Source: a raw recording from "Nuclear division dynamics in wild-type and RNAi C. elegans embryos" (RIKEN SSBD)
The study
A collection of 3D time-lapse recordings of early C. elegans embryos, either wild type or with one gene silenced by RNAi, made to measure nuclear division dynamics.

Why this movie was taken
It is one of the wild-type (N2) recordings in the collection, with no gene silenced; it was not chosen for what it shows and may be uneventful. Imaging is label-free DIC, so there is no fluorescent marker: contrast and apparent shading come from optical differences in the specimen. The six panels are six focal planes of the same embryo, 3.5 µm apart, in reading order (three above, three below), so a nucleus can pass from one panel to the next. They are not six embryos. Material between or beyond these planes may be missed. Scale 0.158 µm per pixel. There are 180 frames, 40 s apart, from 0 to 119.3 min; time zero is the start of the recording, and time since fertilisation is not recorded. Anterior is not marked. Each frame was shrunk and divided by its median brightness, so overall brightness changes between frames should not be interpreted. In this copy 29 frames are missing and appear black; these are gaps in the data, not events.

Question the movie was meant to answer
In an unperturbed embryo, when and where do nuclei divide, and how do their number, position and appearance change over the recording?

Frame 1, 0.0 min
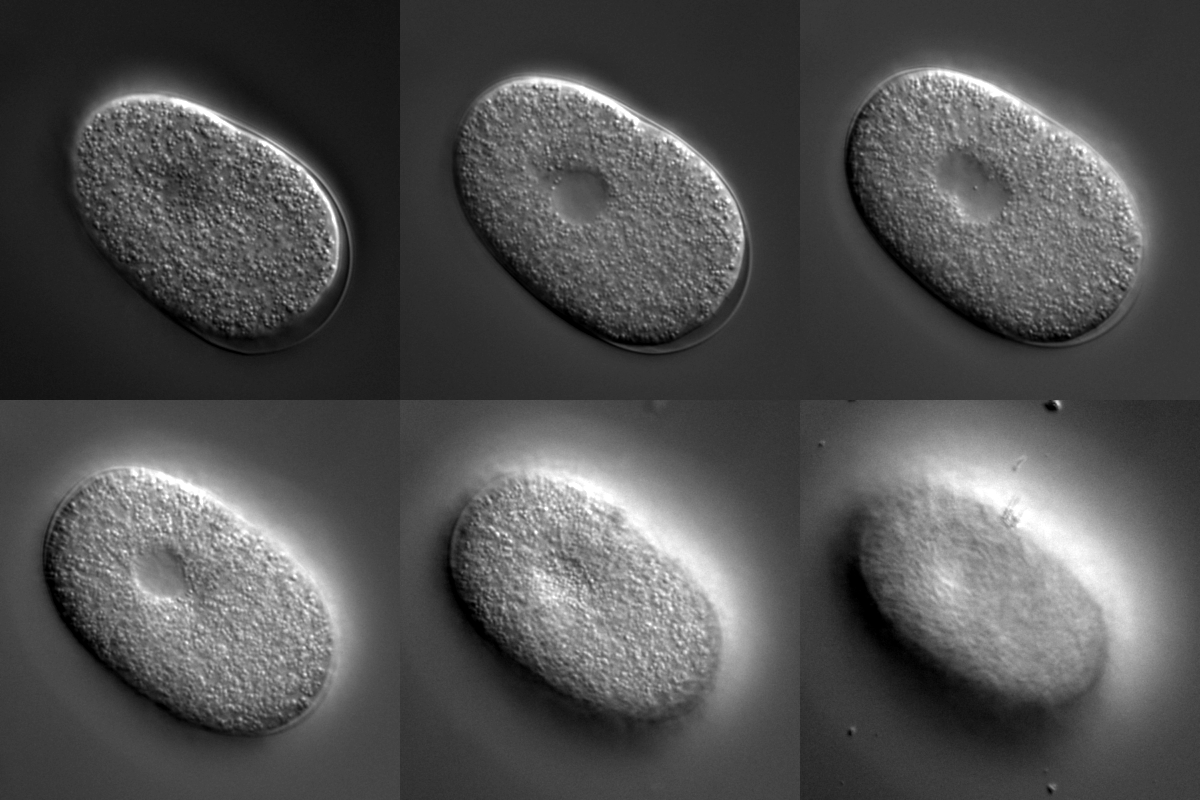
The system is a wild-type *C. elegans* embryo inside its eggshell, still a single cell packed with yolk granules and other organelles. Under DIC, nuclei and spindles show as smooth areas because they exclude these granules. In this species, the egg and sperm pronuclei meet, and microtubules from the sperm-derived centrosomes centre and rotate the pair. PAR proteins polarise the cortex, so the first spindle is pulled posteriorly and cleaves the zygote into a larger AB and a smaller P1. Their descendants then divide on lineage-specific schedules, with AB ahead of P1. With no gene silenced, the recording captures this normal timing and geometry.

At the start, the zygote has no cleavage furrow. One granule-free area, clearest in the second to fourth planes and so several micrometres deep, lies somewhat off centre along the long axis. Its outline is round in the second plane and more irregular in the third, so it is probably the joined pronuclei around the time of centration, shortly before the first mitosis. The two pronuclei cannot be told apart here, and an early spindle region remains possible. Anterior cannot yet be assigned: the complex could be approaching the centre from the posterior or lying slightly anterior of it. The asymmetry of the first cleavage should settle this.

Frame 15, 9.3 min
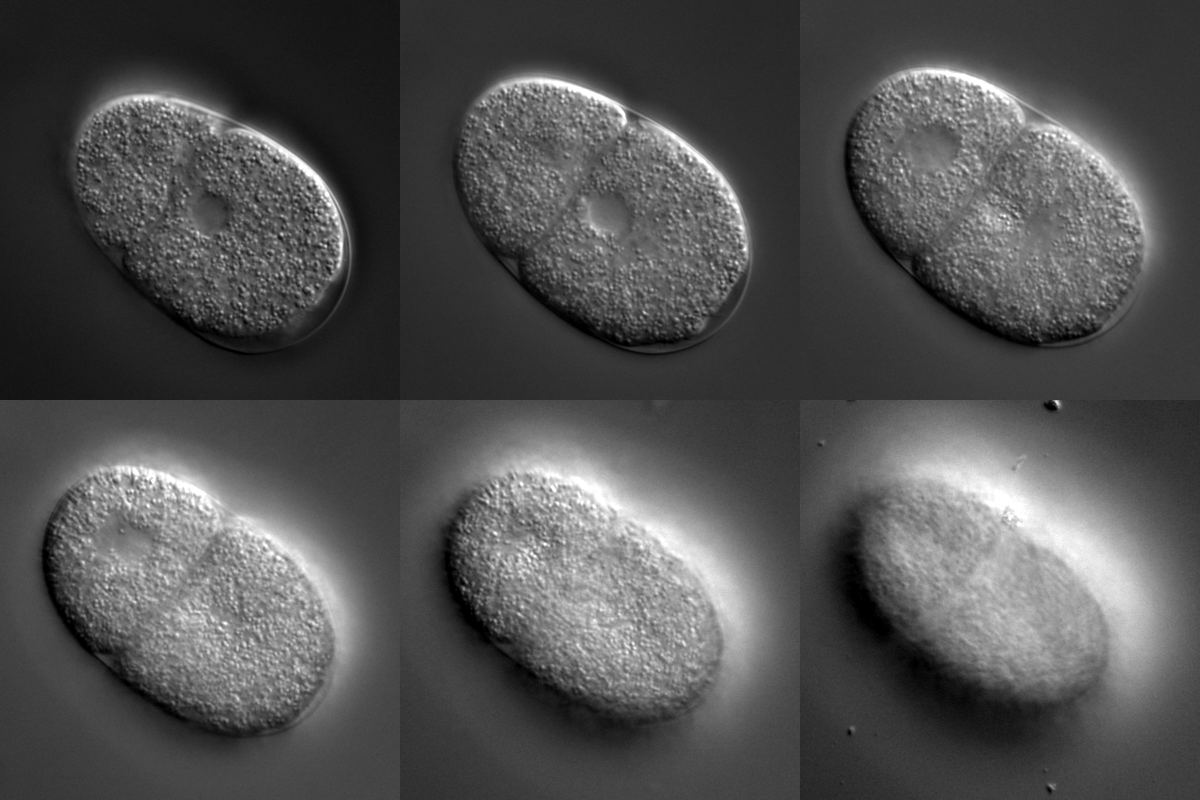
The zygote has completed its first mitosis and divided asymmetrically, and both daughters are now in interphase. The pronuclear complex first moved roughly 4 µm along the long axis and was central, with its outline intact, by 2.0 min, so centration finished before breakdown. By 3.3 min the nuclear outline had broken down, leaving a granule-poor spindle region elongated along the long axis; this stretched further by 4.7 min, with no furrow yet. A furrow was cutting in by 6.7 min, and by 8.0 min a boundary crossed the embryo and each daughter held a small nucleus. The nuclei then enlarged and rounded by 9.3 min, probably as nuclear import swelled them and chromatin decondensed.

The cleavage lies off centre, toward the end where the pronuclear complex began. The smaller daughter there is probably P1, making that end posterior, and the larger is AB. The starting complex was therefore slightly posterior. Stronger posterior cortical pulling by dynein, set by PAR polarity, is the known cause. The AB nucleus sits near the new boundary in the first two planes, with P1's in the third and fourth, so the two lie at different depths. A smooth patch beside the AB nucleus is probably its centrosomal aster.

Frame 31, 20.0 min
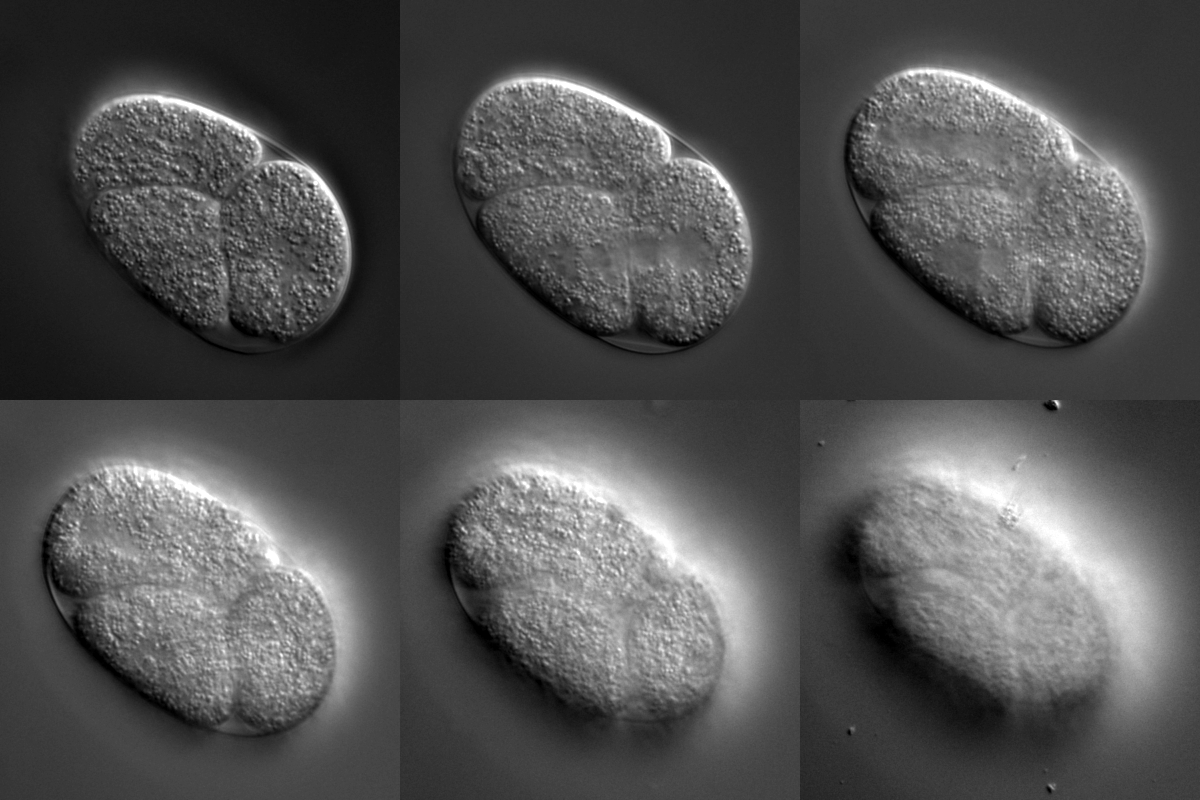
AB has divided ahead of P1, and P1 is now in mitosis, so the two-cell synchrony has broken as expected in wild type. The AB nucleus had moved away from the cell boundary by 11.3 min. By 16.7 min its outline was dissolving, while P1's nucleus was still round. P1's nucleus had blurred by 18.0 min, and a granule-poor spindle region now spans much of P1's length, probably in anaphase, without a furrow. Its lag is therefore roughly two minutes. Other work attributes this to unequal inheritance of mitotic activators such as PLK-1 and CDC-25, plus stronger checkpoint control of replication in P1.

A new boundary crosses AB obliquely, with a smooth area on each side, probably re-forming nuclei or spindle remnants; complete separation is uncertain. Eggshell confinement probably skews AB's division, leaving one daughter at the anterior end (probably ABa) and the other alongside P1 (probably ABp, marking the dorsal side). P1 has stretched along the opposite, presumably ventral, side.

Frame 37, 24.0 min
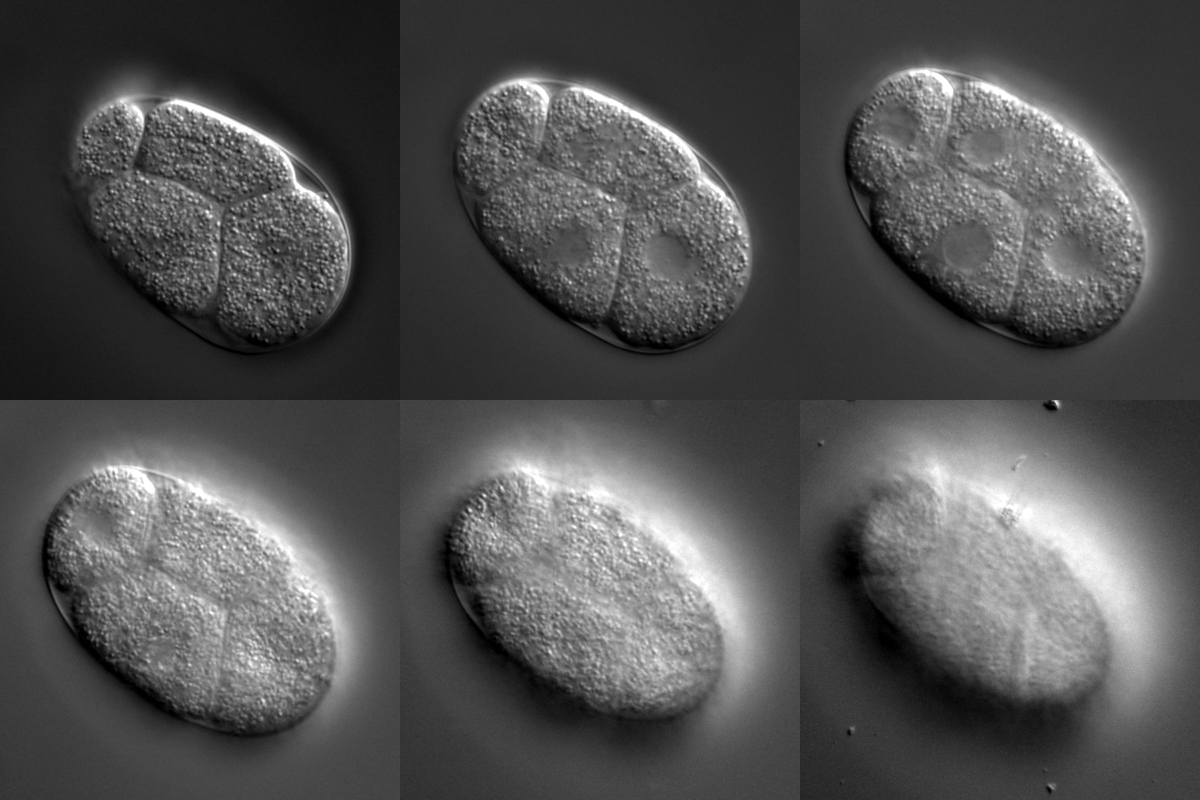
P1 has now completed its division, so the embryo is at the four-cell stage with all four daughters in interphase. P1 was still undivided at 20.7 min. By 21.3 min a boundary crossed it nearer the posterior end, cutting off a small cell, P2, from a larger sister, EMS, again consistent with PAR-dependent posterior spindle displacement. AB's daughters are now clearly separate, each with its own nucleus, which settles the earlier doubt. ABa lies anteriorly, ABp is dorsal and EMS ventral, in the typical diamond.

The nuclei reappear in the order the cells divided: ABa's and ABp's become distinct first and are now large and round, while those of EMS and P2 remain smaller. Nuclear import and chromatin decondensation probably drive this growth.

P2 now touches both ABp and EMS. In other work these contacts carry Notch signalling to ABp and Wnt signalling to EMS, though neither signal is visible here.

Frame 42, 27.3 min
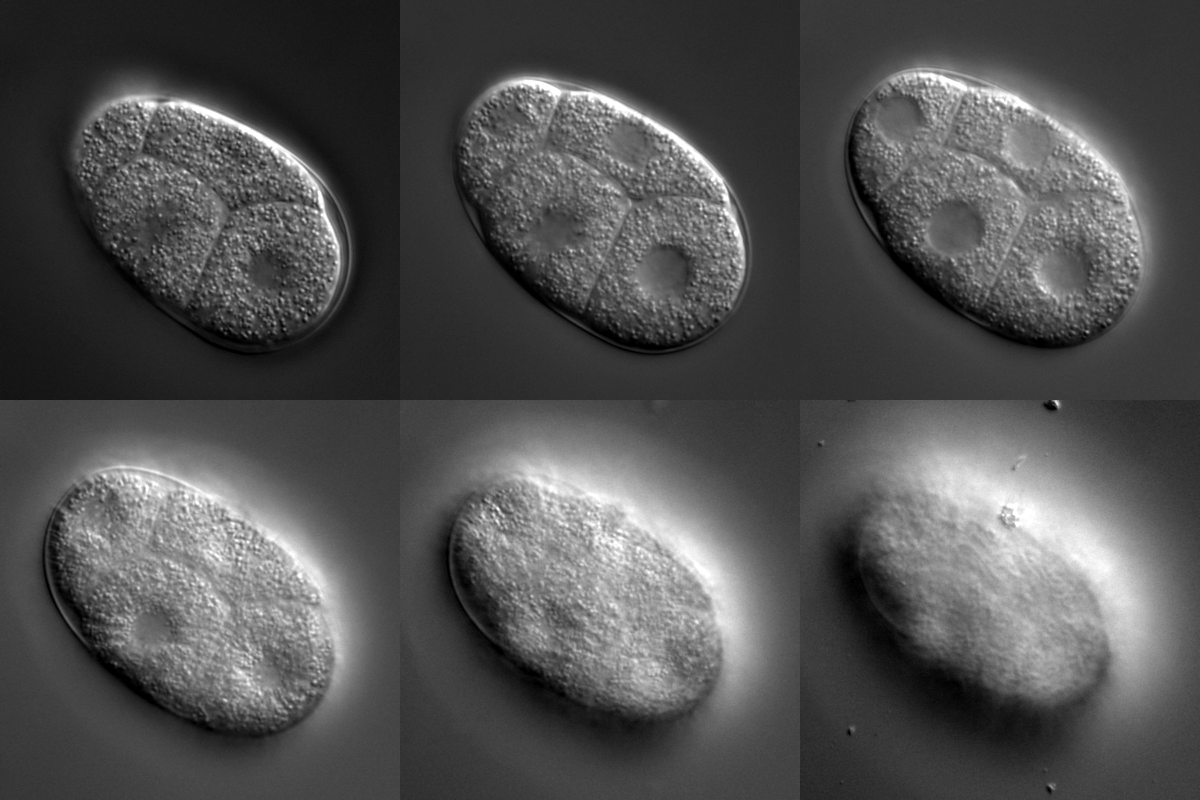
The four-cell embryo is in interphase, enlarging its nuclei and packing its cells more tightly, with no division over this interval. EMS shows the clearest change: its nucleus grows and moves roughly 7 µm from near the P2 boundary toward the cell's middle. Microtubules and dynein probably centre the nucleus-centrosome complex after division leaves it off centre. P2's nucleus also becomes rounder and more distinct, so the P1 daughters are catching up with the AB daughters. All four nuclei keep intact outlines, so none has visibly entered mitosis.

The cells have lost their rounded post-division shapes. Notches where neighbours met at the surface fill in by 27.3 min, and EMS extends anteriorly along ABa as the ABa–ABp boundary tilts. Falling cortical tension and cadherin adhesion within the eggshell probably drive this, widening the contacts available for signalling. ABa's nucleus now reaches the first plane while ABp's is clear in the fourth, so the two AB daughters are offset in depth.

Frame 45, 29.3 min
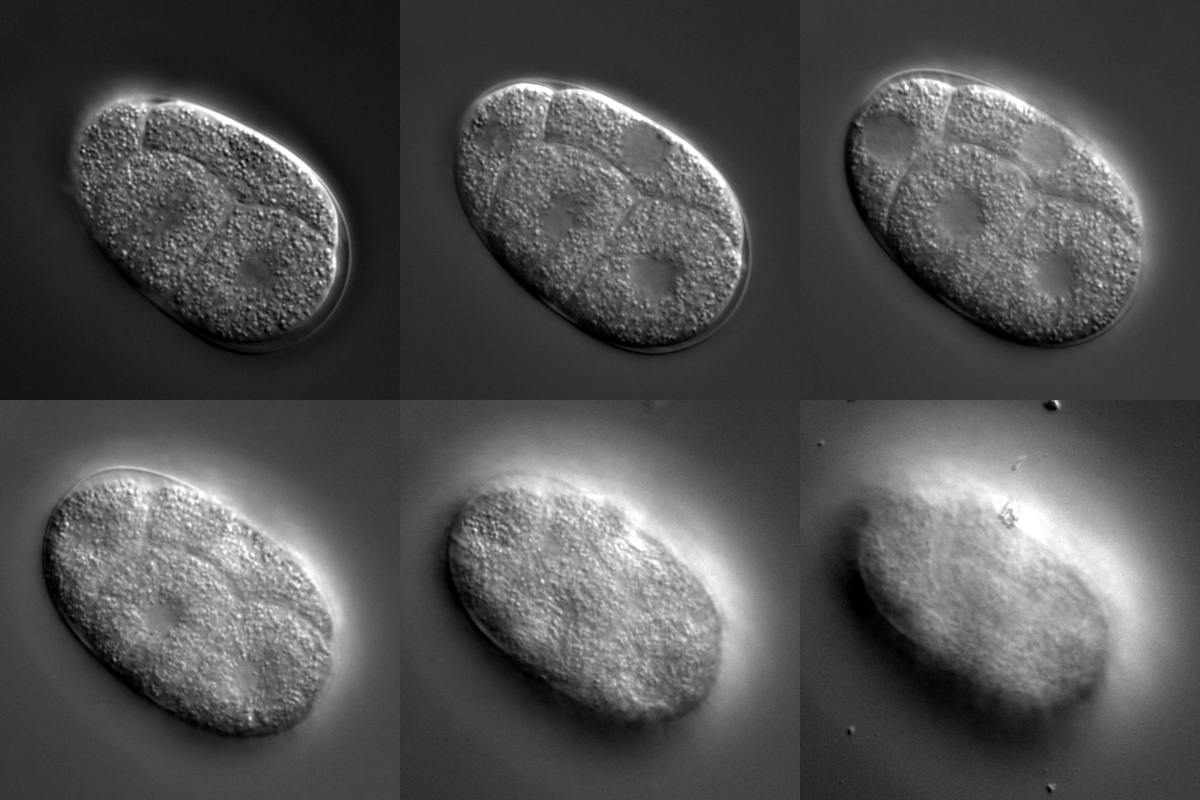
ABa and ABp are probably entering mitosis together, ahead of EMS and P2. Both AB-daughter nuclei had sharp, round outlines at 27.3 min. By 29.3 min their edges are irregular and granules press closer, although a smooth centre remains. This probably marks late prophase and the start of nuclear envelope breakdown, as CDK1 activity rises, but a focal shift could account for some of the blur. Neither cell shows an elongated spindle or a furrow. EMS and P2 keep broad, smooth nuclei, so the AB lead seen at the two-cell stage appears to persist.

Meanwhile, the P1 daughters spread around their AB neighbours. EMS reaches farther anteriorly over ABa, its nucleus shifting a few micrometres the same way, and P2 extends along ABp's posterior side as its nucleus moves inward. Cortical tension and adhesion, perhaps with slight rounding of the AB daughters before division, probably drive this. The ABa–ABp boundary becomes shorter and fainter, probably because it tilts in depth rather than disappearing.

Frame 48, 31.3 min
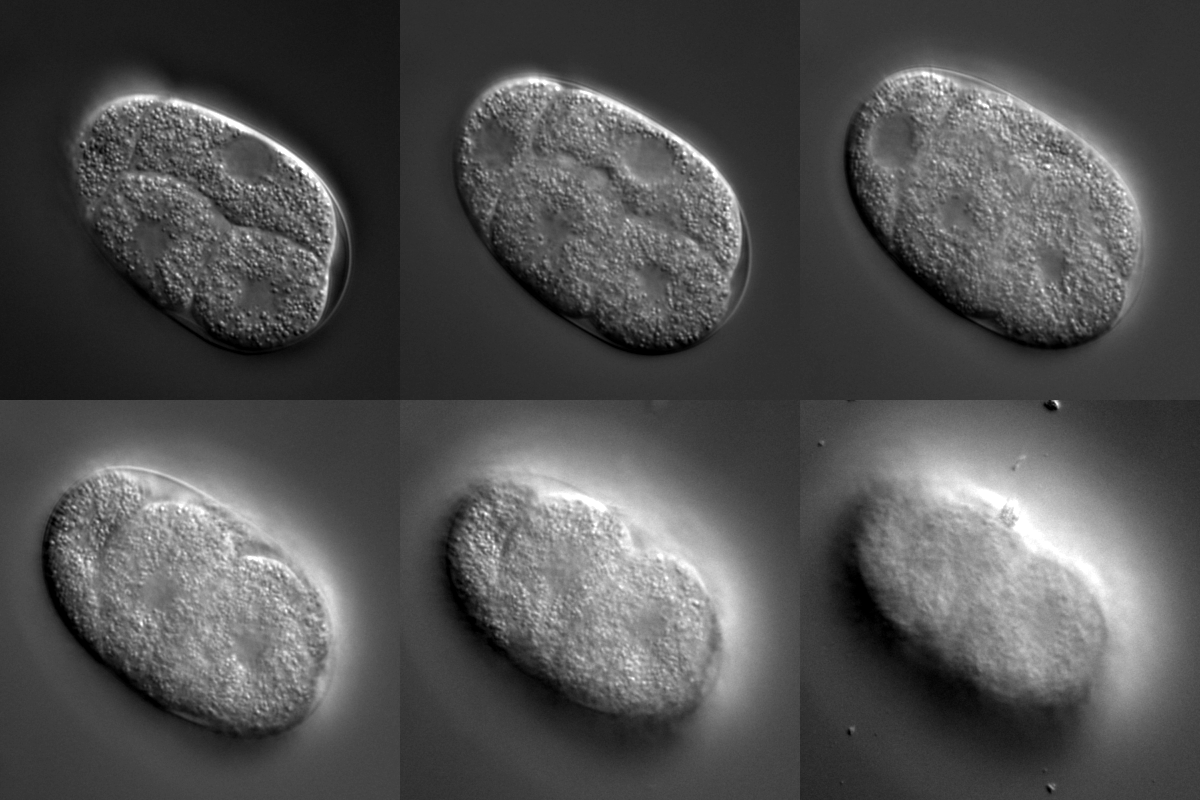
ABa and ABp are now well into mitosis, strengthening the earlier reading, while EMS and P2 remain in interphase with smooth, outlined nuclei. Both AB daughters have lost a clear nuclear outline. Small granule-poor areas, probably spindle or aster regions, recur through several planes without one lengthening within a plane. This suggests spindles lying largely along the viewing depth, roughly left–right, as known for these cells. Anaphase is possible, but neither cell shows a furrow.

The embryo also appears to begin rolling about its long axis. At 30.7 min the EMS nucleus was still distinct in the third plane; by 31.3 min it is clear in the first two, a shift of several micrometres within about 40 s. ABa and ABp now fill the third plane and bulge as rounded lobes in the deeper ones. P2's nucleus, nearer the posterior pole, barely changes depth. Mitotic rounding and elongation in depth, constrained by the eggshell and possibly mounting compression, probably drive the roll. The notches and fluid gaps opening beside the AB daughters fit that rounding.

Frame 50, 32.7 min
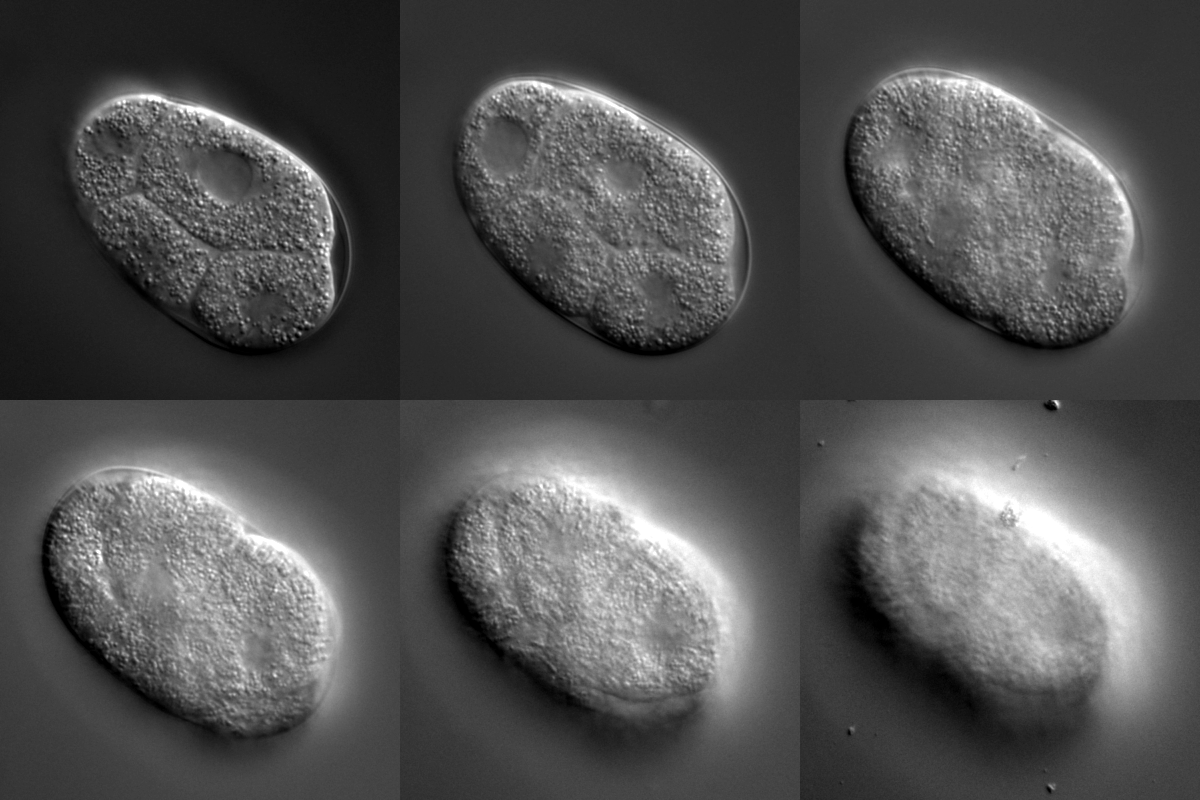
The embryo keeps rolling about its long axis while ABa and ABp remain in mitosis, probably now in late anaphase or telophase. EMS rises to fill much more of the first plane, where its nucleus is now largest and sharpest, and the AB daughters retreat from that plane. P2's nucleus now follows, from clearest in the third plane to clearest in the second. The roll therefore reaches the posterior pole, but later or less strongly than EMS's shift.

Each AB daughter's granule-poor region forms a slanting column through several planes, leaning toward the EMS side with depth. This supports spindles lying largely in depth and tilting with the roll. Anaphase elongation in these cells, confined by the eggshell, is probably driving it, but no furrow is visible yet.

The deep ABa–ABp notch and nearby gaps largely close, probably because the lobes turn and press together. EMS's nucleus shifts a few micrometres posteriorly; its outline and P2's stay intact, so neither has visibly entered mitosis.

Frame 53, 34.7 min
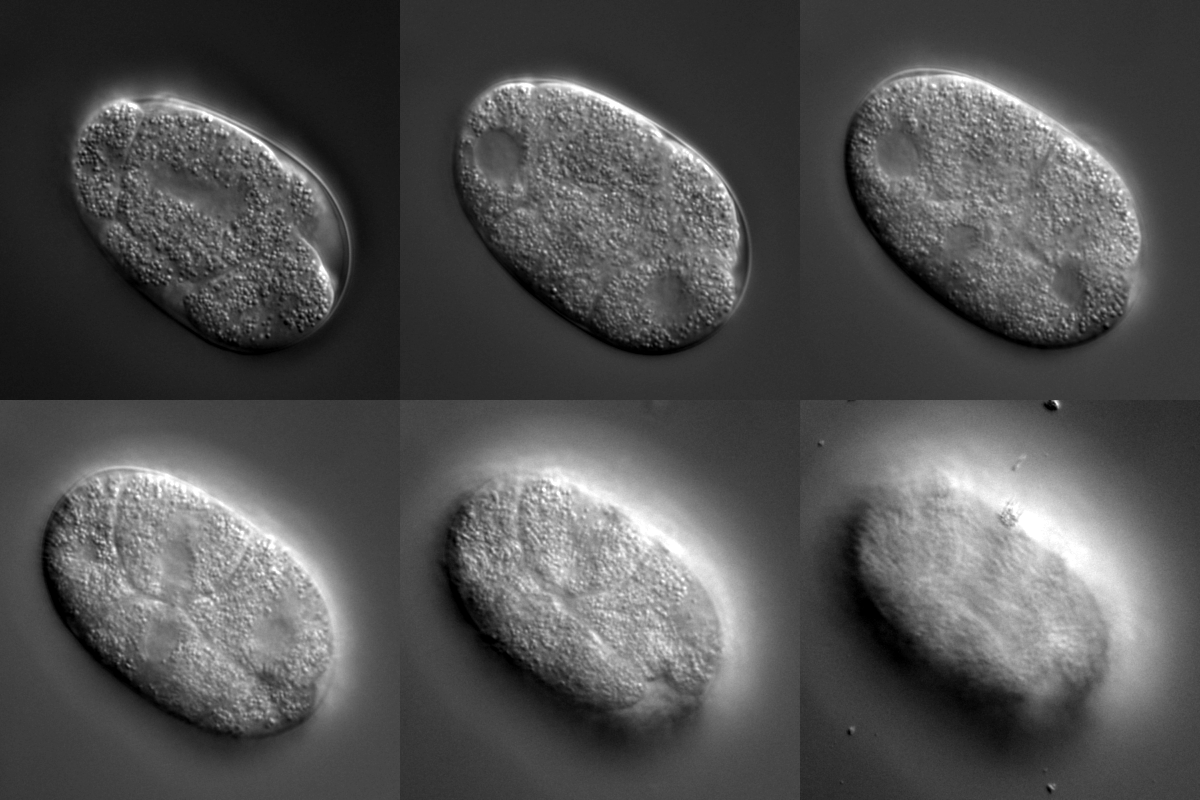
ABa and ABp have completed their division while EMS has entered mitosis, so the embryo now has six cells: four AB granddaughters, EMS and P2. Four AB-lineage nuclei can be counted: one near the anterior pole in the second and third planes, one spanning the third and fourth, and two more in the fourth, one of them beside P2. New boundaries, clear by 34.0–34.7 min, separate them. The sister nuclei's depth offsets support largely left–right spindles tilted by the roll.

EMS's nucleus loses its crisp outline from 33.3 min, and by 34.7 min a granule-poor spindle region stretches along the anterior–posterior axis, without a furrow. In other work, Wnt and Src signalling from P2 orients this spindle. EMS pulls back from the eggshell at its anterior end, beside ABa's progeny, probably through mitotic rounding. P2, at the opposite, posterior pole, keeps a round, sharply outlined nucleus in the second and third planes, preserving its lag.

